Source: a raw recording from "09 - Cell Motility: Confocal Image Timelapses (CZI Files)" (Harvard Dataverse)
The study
Live cells with a constitutive red reporter were imaged hourly in hydrogels (3D culture inferred) under three conditions: Control, Stiff (inferred: gel stiffening) and CondMed (inferred: conditioned medium). Each had three gels and three fields per gel, in four sessions. Species, cell type, gel composition, treatment timing and dose, and the meaning of hour 0 are not stated.

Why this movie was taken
It is one of this set of cell-motility recordings: CondMed, gel 2, field 3, labelled hours 65-74 (file clocks suggest up to 1 h earlier). Ten frames, 1 h apart, span 9 h. Both panels show one 639 µm field (10x/0.30, 1.07 µm/pixel). Left: red reporter in grey, a maximum projection of 27 confocal planes (nominal step 5.67 µm), so depth is lost. Right: the same signal in red over brightfield (middle plane only), used by the authors to track gel drift. Drift in xy and focus is uncorrected: motion shared by the whole field is not cell migration, and cells can brighten or fade by changing depth. The brightest parts saturate. Objects without red may lie outside the imaged depth; large round outlines are unidentified.

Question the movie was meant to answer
Do the labelled cells move or change shape relative to the gel over these hours, and if so, how?

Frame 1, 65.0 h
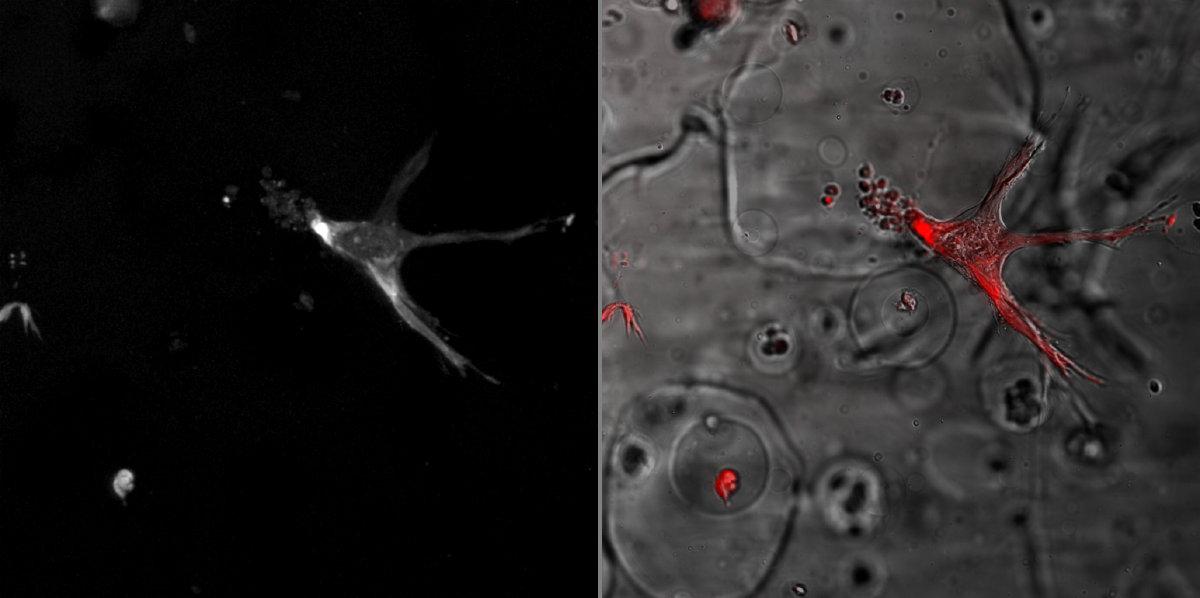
The labelled cell in the centre is spread and anchored in the gel. It has a broad body with three long arms, the longest nearly 200 µm, which split into fine tips. A faint thread joins the longest arm to bright labelled specks, and an unlabelled thread runs from the shortest arm to a small knob. This form is typical of mesenchymal cells such as fibroblasts, although the cell type is not stated; in synthetic 3D matrices, dermal fibroblasts are likewise multipolar, with vinculin-rich protrusion tips (PMC3857815). Such cells generally grip the matrix at the tips and pull with actomyosin, and advance only if the rear releases and the surroundings yield or are degraded. Conditioned medium, if that is the treatment, would supply secreted factors that could shift this balance.

The reporter fills the cell, so it shows shape and local thickness or concentration rather than signalling or force. It is brightest in a blunt stub opposite one arm, probably cytoplasm gathered in a thick, retracting rear, though one frame cannot give direction. Against the stub lies a cluster of weakly labelled spherules, which could be shed blebs, retraction remnants or a dead neighbour's fragments.

Elsewhere, a compact labelled cell with one short tail sits inside a round outline, and dark, lobed clumps are probably dead cells. At the field's edge, forked labelled tips suggest another spread cell. The hours ahead test whether the arms' traction moves the body relative to these neighbours.

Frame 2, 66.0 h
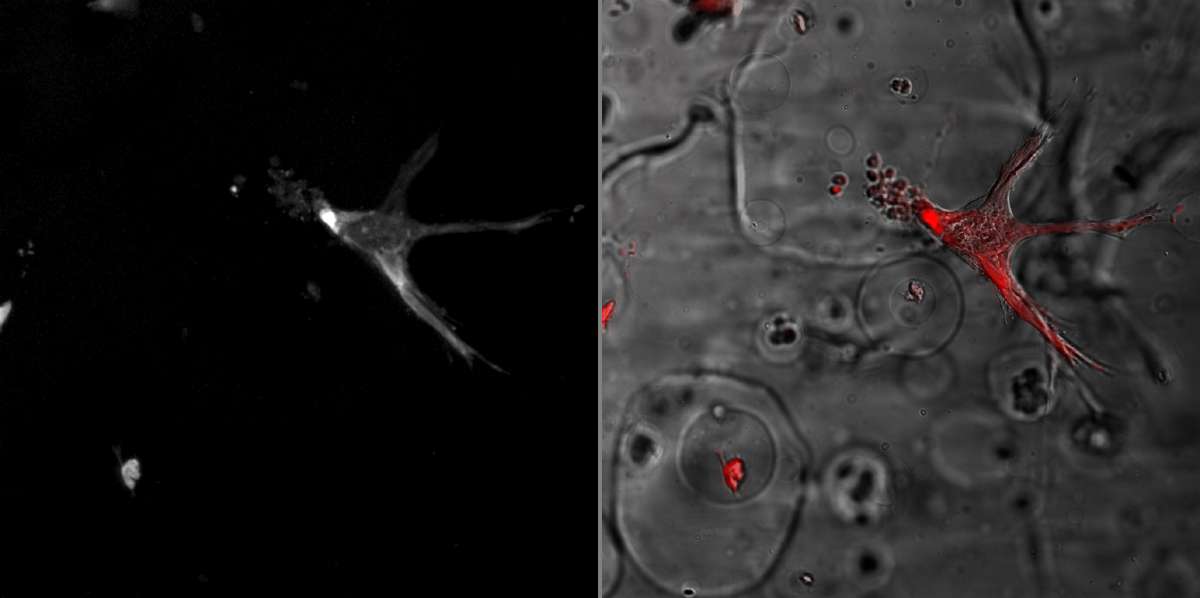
The labelled cell in the centre stays anchored. Its body, bright stub and the adjoining spherules all shift together with the unlabelled gel objects, so this is drift, not migration. The thick part of its longest arm still ends at the same place in the gel, but the specks at the arm's far tip lose most of their reporter and the thread joining them dims. The tip is probably thinning or letting go and leaving a remnant stuck to the matrix, although brightfield still shows fine threads across the gap, so release is not shown.

The cell at the field's edge moves most. Its forked tips have withdrawn by about 30 µm relative to the gel into one short, bright process, and its near side lies about 10 µm farther from the labelled specks beside it. Fine unlabelled threads now fan out from those specks, probably retraction fibres, which other cells leave behind a trailing edge or a retracted protrusion (PMC11081009). This suggests actomyosin-driven retraction after the tips detached, gathering cytoplasm into a thicker end.

The compact cell in the round outline keeps its short tail and puts out a thin process on the opposite side, while its centre hardly moves. It is therefore probably alive and probing its surroundings.

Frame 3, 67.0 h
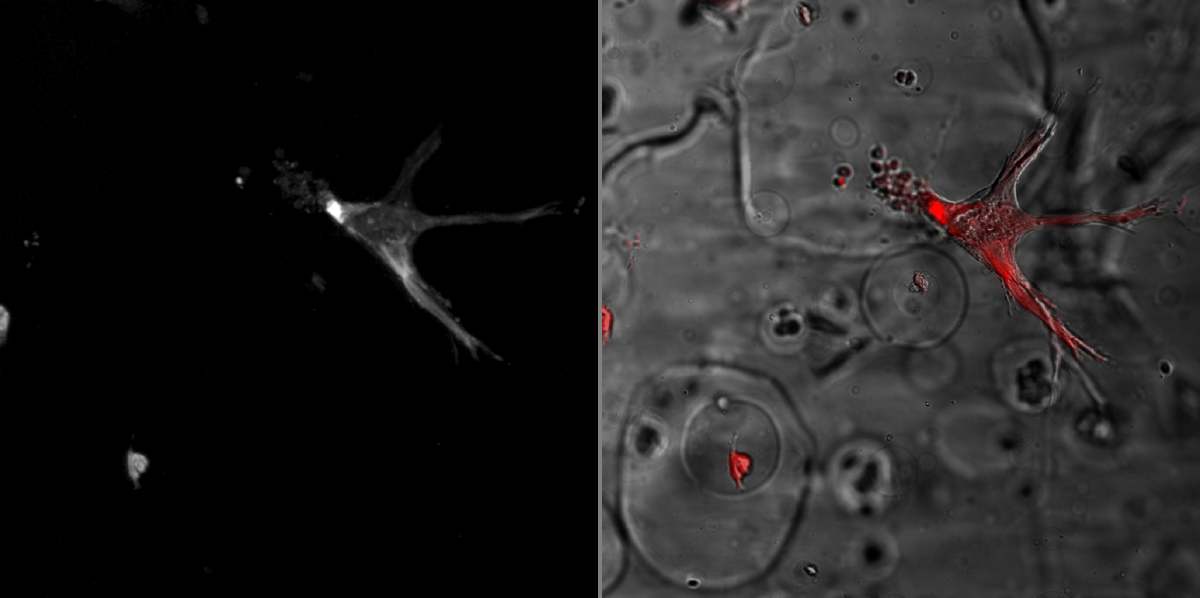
The central labelled cell keeps its body in place but gives up two of its finest tips. Its bright stub, body and thick arms shift only with the unlabelled gel objects. The arm opposite the stub draws in its finest tip by about 9 µm, leaving a labelled speck at the old position. The thread of the shortest arm now ends nearly 30 µm short of the knob it reached an hour ago. The longest arm keeps the same gap to its specks, which supports remnants stuck to the matrix. Probably the thicker anchors still balance the cell's contractile pull while weak distal contacts fail; a stiff or confining gel could also hold the body, and force is not measured here.

The cell at the field's edge continues to withdraw. Its pointed process is now blunt and rounded, and its near side lies about 13 µm farther from the nearby specks, with threads spanning the widening gap. This fits movement of the whole cell away from them, although most of it is out of view.

The compact cell stays within its round outline, shifting only 2-3 µm. Its body has become more wedge-shaped and carries thin processes on opposite sides, so it reshapes without travelling.

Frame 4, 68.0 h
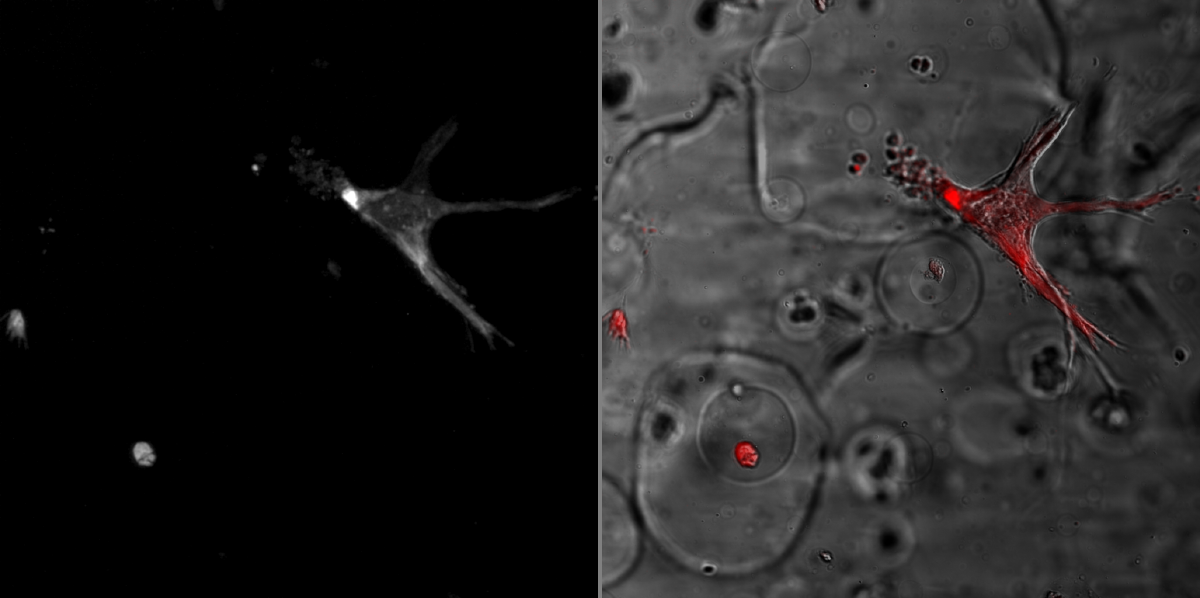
The cell at the field's edge is the one that migrates furthest this hour. Drift brings most of its body into view, showing a compact cell that has moved about 15-20 µm farther from the labelled specks near it, while those specks follow the gel. Fine unlabelled threads run from its trailing side toward the specks, probably retraction fibres leading to old adhesion sites. Several thin labelled spikes now stand out on its opposite side, as expected if actin is pushing a new front while the rear releases.

The compact cell in the round outline has lost both thin processes and rounded up, and its centre jumps about 9 µm sideways within the outline, far more than in either previous hour. Withdrawn adhesions fit best, since releasing one process could let the cell recoil, but passive rolling could also shift a rounded cell. One frame cannot separate a pause from division or early death.

The central cell's body still shifts only with the gel. The gap beyond its longest arm is unchanged and the finest tip opposite the stub draws in only a few micrometres more, so its main anchors continue to hold.

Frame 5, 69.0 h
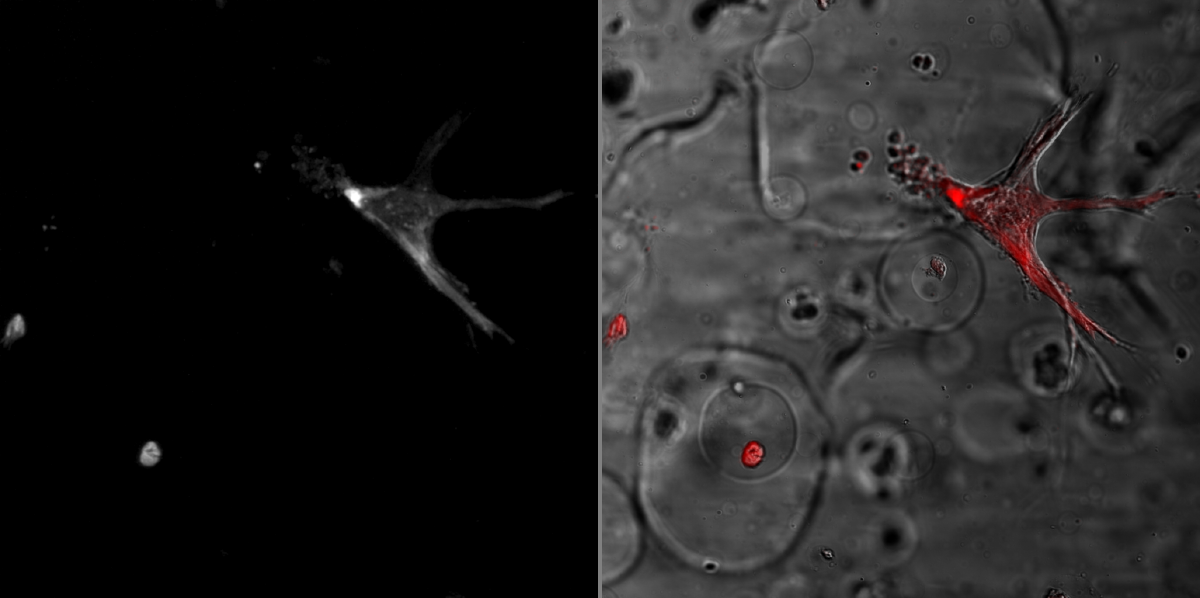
The compact cell in the round outline keeps moving without arms. It shifts about 6 µm, largely undoing the sideways jump of the previous hour, while the outline and the small particle on its rim follow the gel drift. It remains one body, now slightly oval with uneven internal signal and no long arm, so division is not seen. A back-and-forth path of this kind gives little net travel. Short-range cortical contraction or blebbing could move it without stable adhesions, although passive rolling in a fluid-filled space is also possible, if the outline bounds one.

The cell at the field's edge keeps moving away from the specks near it, but only by roughly 5-8 µm. Its several thin spikes have given way to a tapered end pointing toward the field's edge, as expected if one protrusion is becoming dominant.

The central cell's stub and body make no clear net advance. Brightfield shows new fine fingers beyond the thick end of its shortest arm, so this arm may be probing again where its thread was lost. Reporter is fainter toward all its tips, but unlabelled surroundings and inert-looking debris dim too, so weaker detection explains this better than loss of grip.

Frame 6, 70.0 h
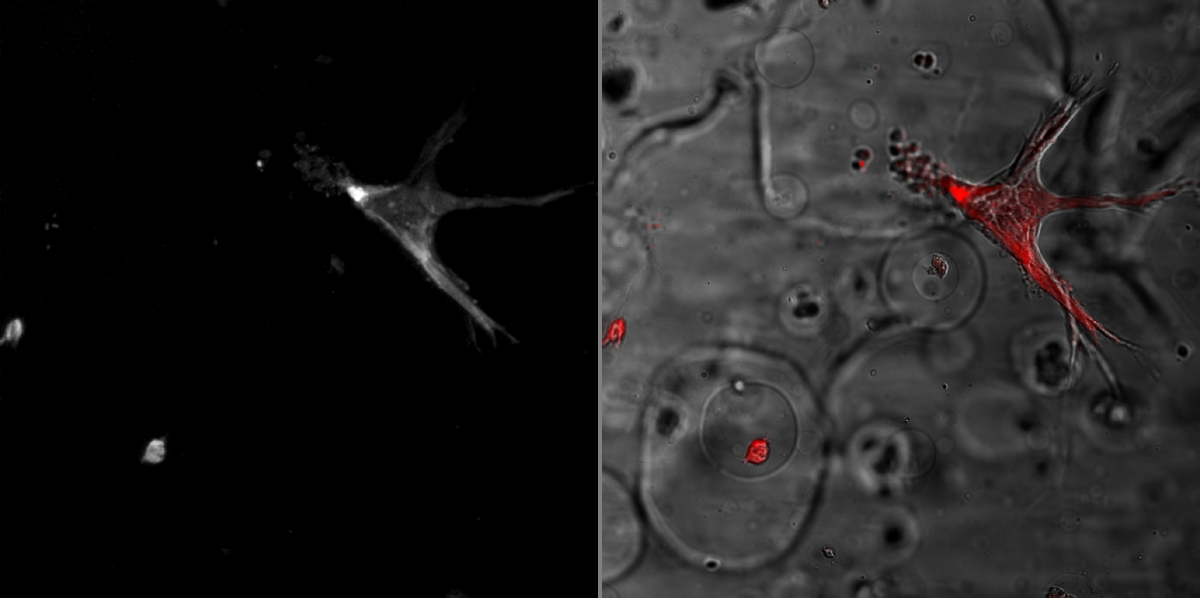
The compact cell in the round outline is re-polarising, so its rounding at 68 h was probably a pause; no sign of division or collapse has followed. Its body is now angular, with short labelled spikes at roughly opposite ends, as expected if actin is pushing out again. After allowing for drift, it gains only about 5 µm. Without one dominant, well-gripped end, probing like this yields little travel.

The cell at the field's edge continues away from its specks at a similar pace, roughly 7 µm, and has become more angular and tapered.

The central cell's body and stub move only with the gel, but its shortest arm is growing. Brightfield shows several thin fingers reaching roughly 10-20 µm farther beyond the thick end, back toward the knob where its earlier thread ended. Actin-driven extension along the old track would fit, although actin is not labelled. Signal in the longest arm also reaches some 10-20 µm farther toward its old tip; returning brightness in a surviving thin link could explain this, so neither detachment nor re-extension is established there.

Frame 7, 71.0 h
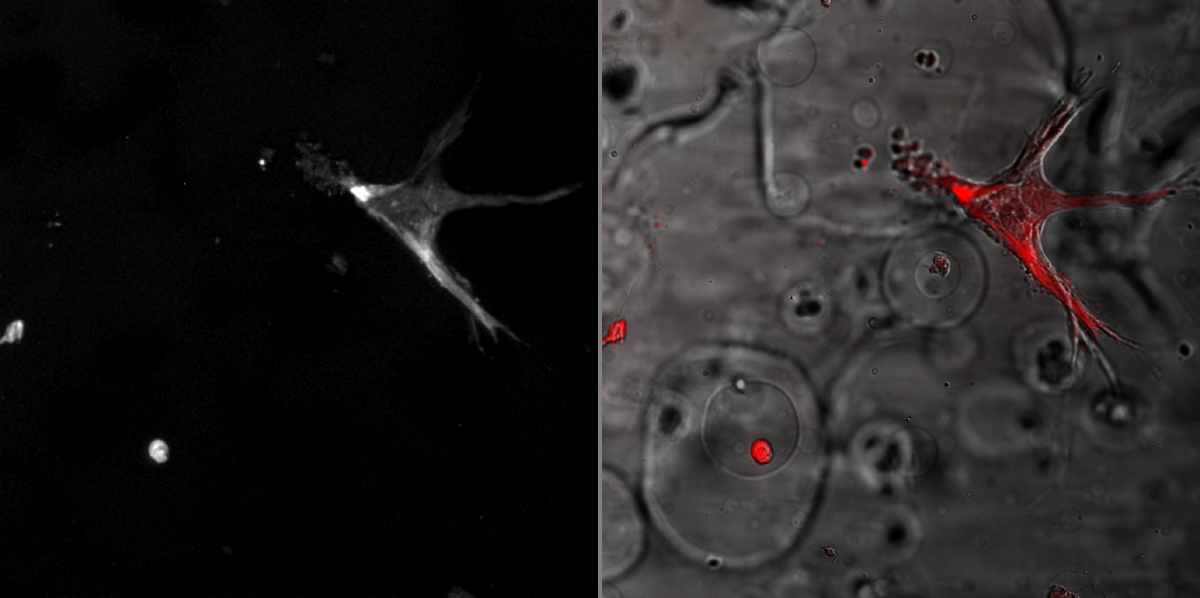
The compact cell in the round outline has rounded up again, so its re-polarisation did not last. Its opposed spikes are gone, leaving a smooth oval that moves within 3 µm of its outline. This second rounding, after the one at 68 h, suggests repeated short-lived probing: actin pushes out spikes, they fail to secure grip, and cortical tension probably pulls the cell round again. Early mitosis or decline could look similar, but one body and no fragments are seen.

The cell at the field's edge has nearly paused, moving at most a few micrometres from its specks. It has lost its small spikes and become a wedge, while fine threads still trail toward the specks; these may still tether it.

The central cell's body and stub again follow only the gel. Reporter now enters the thin fingers of its shortest arm, ending about 30 µm beyond its previous reach, while the fingers themselves lengthen only slightly in brightfield. Cytoplasm may be filling processes already made, but background and debris also brighten this hour, so better detection contributes. Reporter in its longest arm falls back by roughly 10 µm despite this, with thin tips still visible beyond it in brightfield.

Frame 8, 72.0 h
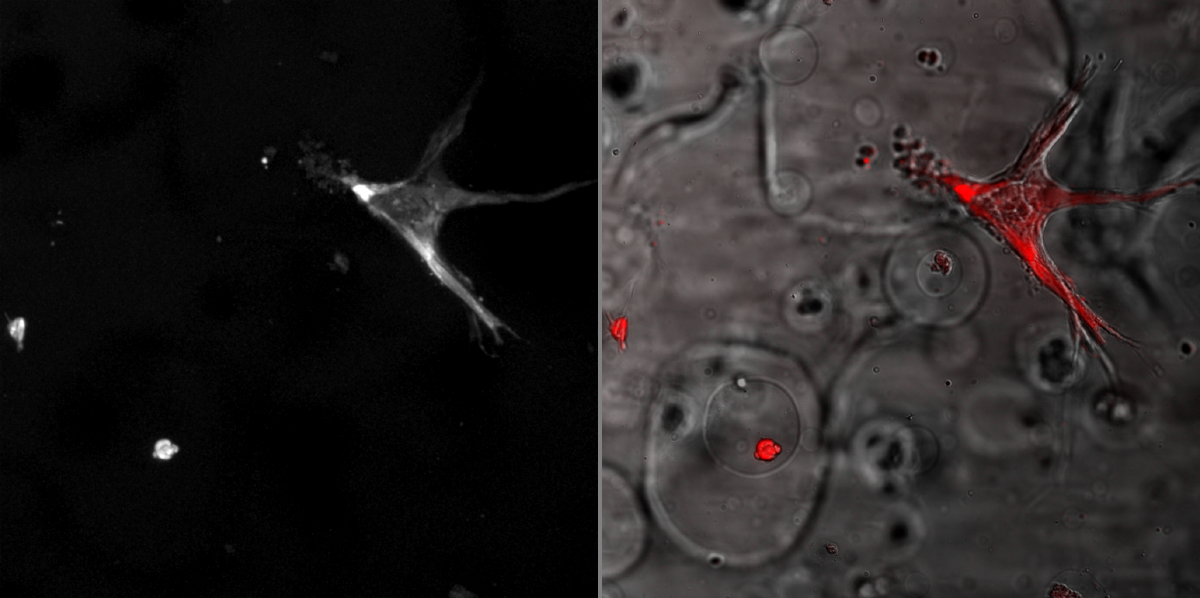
The compact cell in the round outline becomes active again, now through rounded lobes rather than thin spikes. The smooth oval of 71 h carries small, bulbous projections on opposite sides and has shifted about 5-6 µm beyond the drift. These look like blebs, which in other cells form when actomyosin contraction raises internal pressure and drives cytoplasm into spherical membrane expansions (PMC6158345). That could nudge a poorly adherent cell along, but blebbing also occurs in early apoptosis, and hourly frames cannot show whether these lobes retract. The body remains bright and whole, so death is not established.

The cell at the field's edge now keeps pace with its specks, so its travel has paused. It is still remodelling: the wedge has put out a thin spike on one side and a blunt process away from the specks, probably renewed protrusion without productive traction.

The central cell's body and stub again follow only the gel, while its shortest arm extends. Its foremost fingers reach about 10-15 µm farther, level with the knob, and a side finger present an hour ago is gone, as if one branch were being favoured. Reporter in the longest arm again reaches the field's edge, so its true end cannot be followed.

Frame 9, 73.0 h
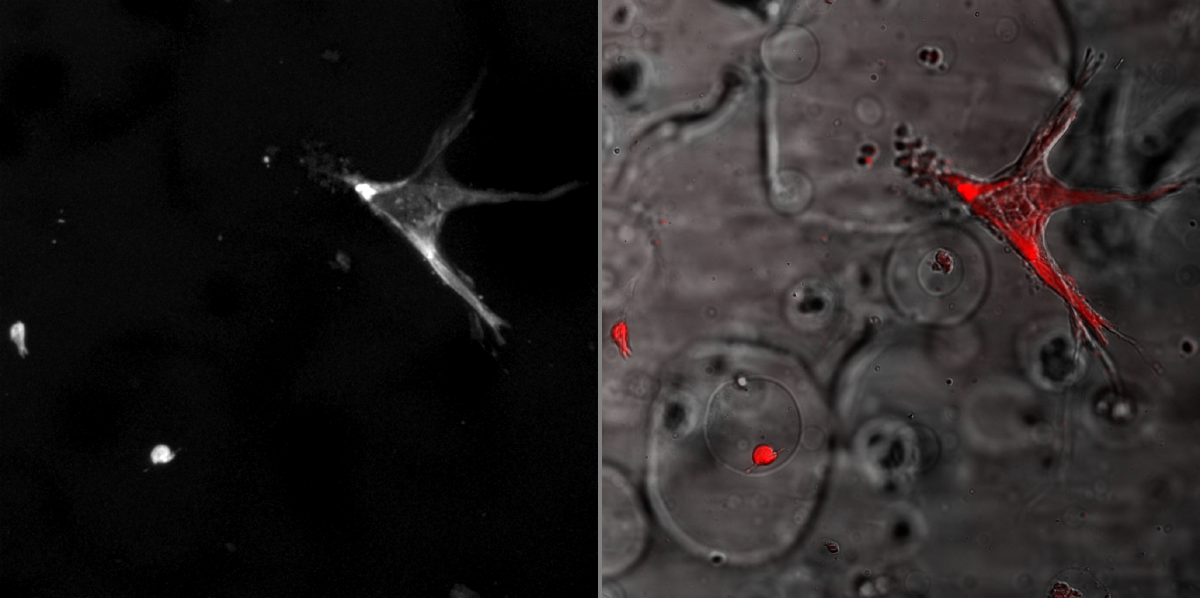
The cell at the field's edge lengthens into a blunt-ended body with a narrow, forked tapered end, and its centre moves roughly 8-9 µm farther from its specks, which follow the gel. Its far end gains about 10 µm and its near side about 6 µm. One of its renewed protrusions probably gained grip while the trailing side partly released, as in stop-and-go travel.

The compact cell in the round outline has lost most of its rounded lobes, and thin processes now project from opposite sides. Such reversibility favours blebbing in a living cell over apoptosis. Its roughly 8 µm displacement, while the outline stays with the gel, is among its largest hourly steps, close to that at 68 h. Weak new adhesions could have pulled it, though passive rolling remains possible.

The central cell's body and stub again follow the gel, but its arms diverge. Reporter leaves the last 15 µm or so of the fine tip opposite the stub, with only a speck remaining, while the fingers of the shortest arm extend about 5 µm more and hold their signal. The brightfield thread of the emptied tip persists, so cytoplasm probably withdrew along it, although a local focus change cannot be excluded. Reporter also recedes about 10 µm in the longest arm.

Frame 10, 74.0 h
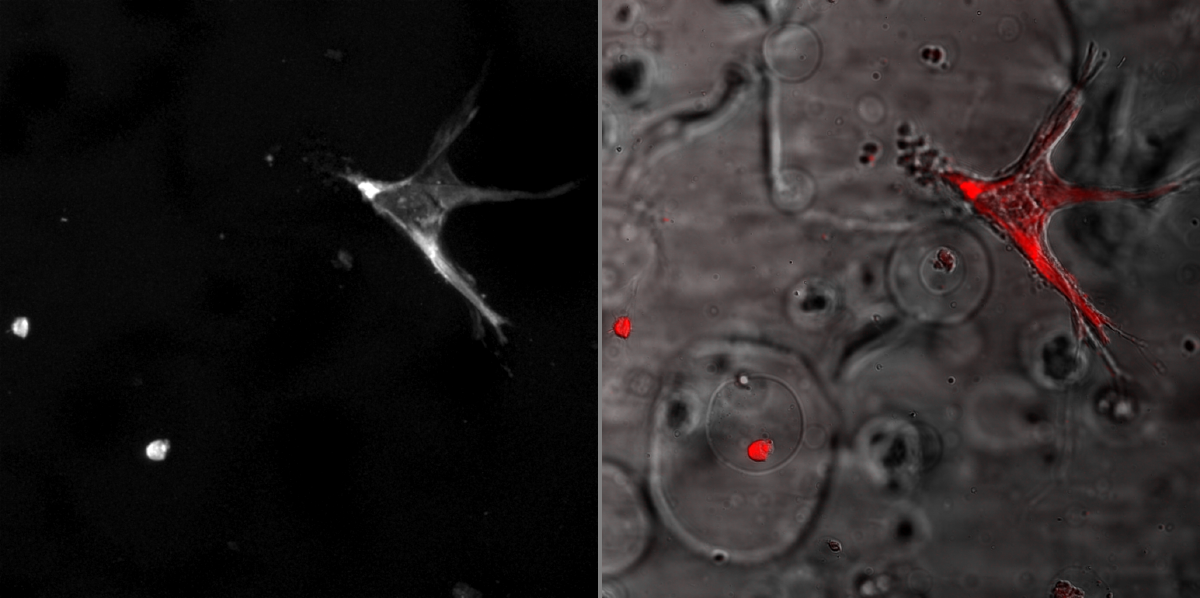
The cell at the field's edge loses the grip it seemed to have gained. Its tapered end has withdrawn and the body has shortened from roughly 38 to 23 µm, so its centre now lies 8-9 µm closer to the specks. The near side shifts only about 3 µm, suggesting that the far protrusion detached and actomyosin contraction gathered the cell toward the still-held side. The lengthening of the previous hour was therefore largely temporary. Short spikes now stand out around the rounded body, so it is still probing, without a dominant front.

The compact cell has withdrawn both thin processes and rounded up, keeping one small lobe, yet it moves about 7 µm within its outline, partly back toward where it began. Recoil from a released process could do this, but so could passive rolling; moving this far without visible arms weakens the case for adhesive pulling.

The central cell's shortest arm continues to extend, its forked fingers a few micrometres farther and now past the knob its thread reached at 65 h. The body again follows the gel this hour. Across nine hours the cell stays spread and anchored, its body shift no clearer than local gel distortion, while it trades weak tips for new ones. The edge cell has stopped well short of sustained travel, and the compact cell has only gone back and forth.

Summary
Three labelled cells behave differently here. The central cell stays spread on three arms, and its body moves essentially with the gel from 65 to 74 h, but its tips turn over. The shortest arm loses its distal thread by 67-68 h, leaving a knob in the gel, then grows new forked fingers from 69-70 h that pass the knob by 74 h. The fine tip opposite the stub loses reporter in two steps, about 9 µm at 67 h and 15 µm at 73 h, leaving a labelled speck. The thick part of the longest arm ends at the same place at 65 and 66 h; its tip specks fade and its later signal fluctuates, so release and regrowth are not established there.

The cell at the field's edge withdraws its forked tips by 66 h and moves away from gel-borne specks, its near side gaining about 57 µm by 70 h, fastest at 68 h. It then slows, pauses at 72 h, elongates at 73 h and shortens at 74 h.

The compact cell alternates between thin processes (66-67, 73 h), rounding (68, 71, 74 h), spikes (70 h) and lobes (72 h) inside its round outline. Actin protrusion, weak grip and cortical contraction probably drive both smaller cells.

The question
The movie answers partly. Labelled cells clearly change shape relative to the gel, but sustained migration is limited to the edge cell, at 65-70 h. The compact cell steps 7-9 µm at 68, 73 and 74 h, often reversing, and ends only 10-12 µm from its start. The central body shifts by only about 4-8 µm in nine hours, hardly more than the 2-6 µm distortion of gel landmarks; its stub draws some 6-7 µm away from the spherules. Mechanism is inferred: actin, adhesion and force are unlabelled and depth is lost. Reporter and background dim toward 69-70 h and brighten at 71-72 h, as in a control recording, so reporter reach alone is weak evidence of growth. One CondMed field cannot show a treatment effect.

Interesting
1. The central cell's arms change unequally: the shortest arm extends in brightfield and fills with reporter, while the fine tip opposite the stub empties. Cytoplasm may be shifting between arms before a change of direction. Confidence is moderate for the shortest arm, because the knob and a nearby particle stay fixed as references, and low for the link between arms; 3D volume measurements with a membrane marker and minute-scale imaging would test it.

2. The spherules beside the stub lose reporter signal between 72 and 74 h while other debris stays bright, and the stub tapers, slowly drawing away from them. They may be shed rear fragments or a dead neighbour losing its contents, though a local depth change could contribute. The fading is moderately certain, their origin is not; annexin V, a membrane dye and earlier imaging could separate these.

3. The compact cell reshapes repeatedly but never leaves its outline, perhaps a fluid pocket offering little grip. Confidence is moderate for confinement and low for the cause. Fluorescent dextran, tracer beads and adhesion or myosin inhibition would distinguish rolling from active movement.

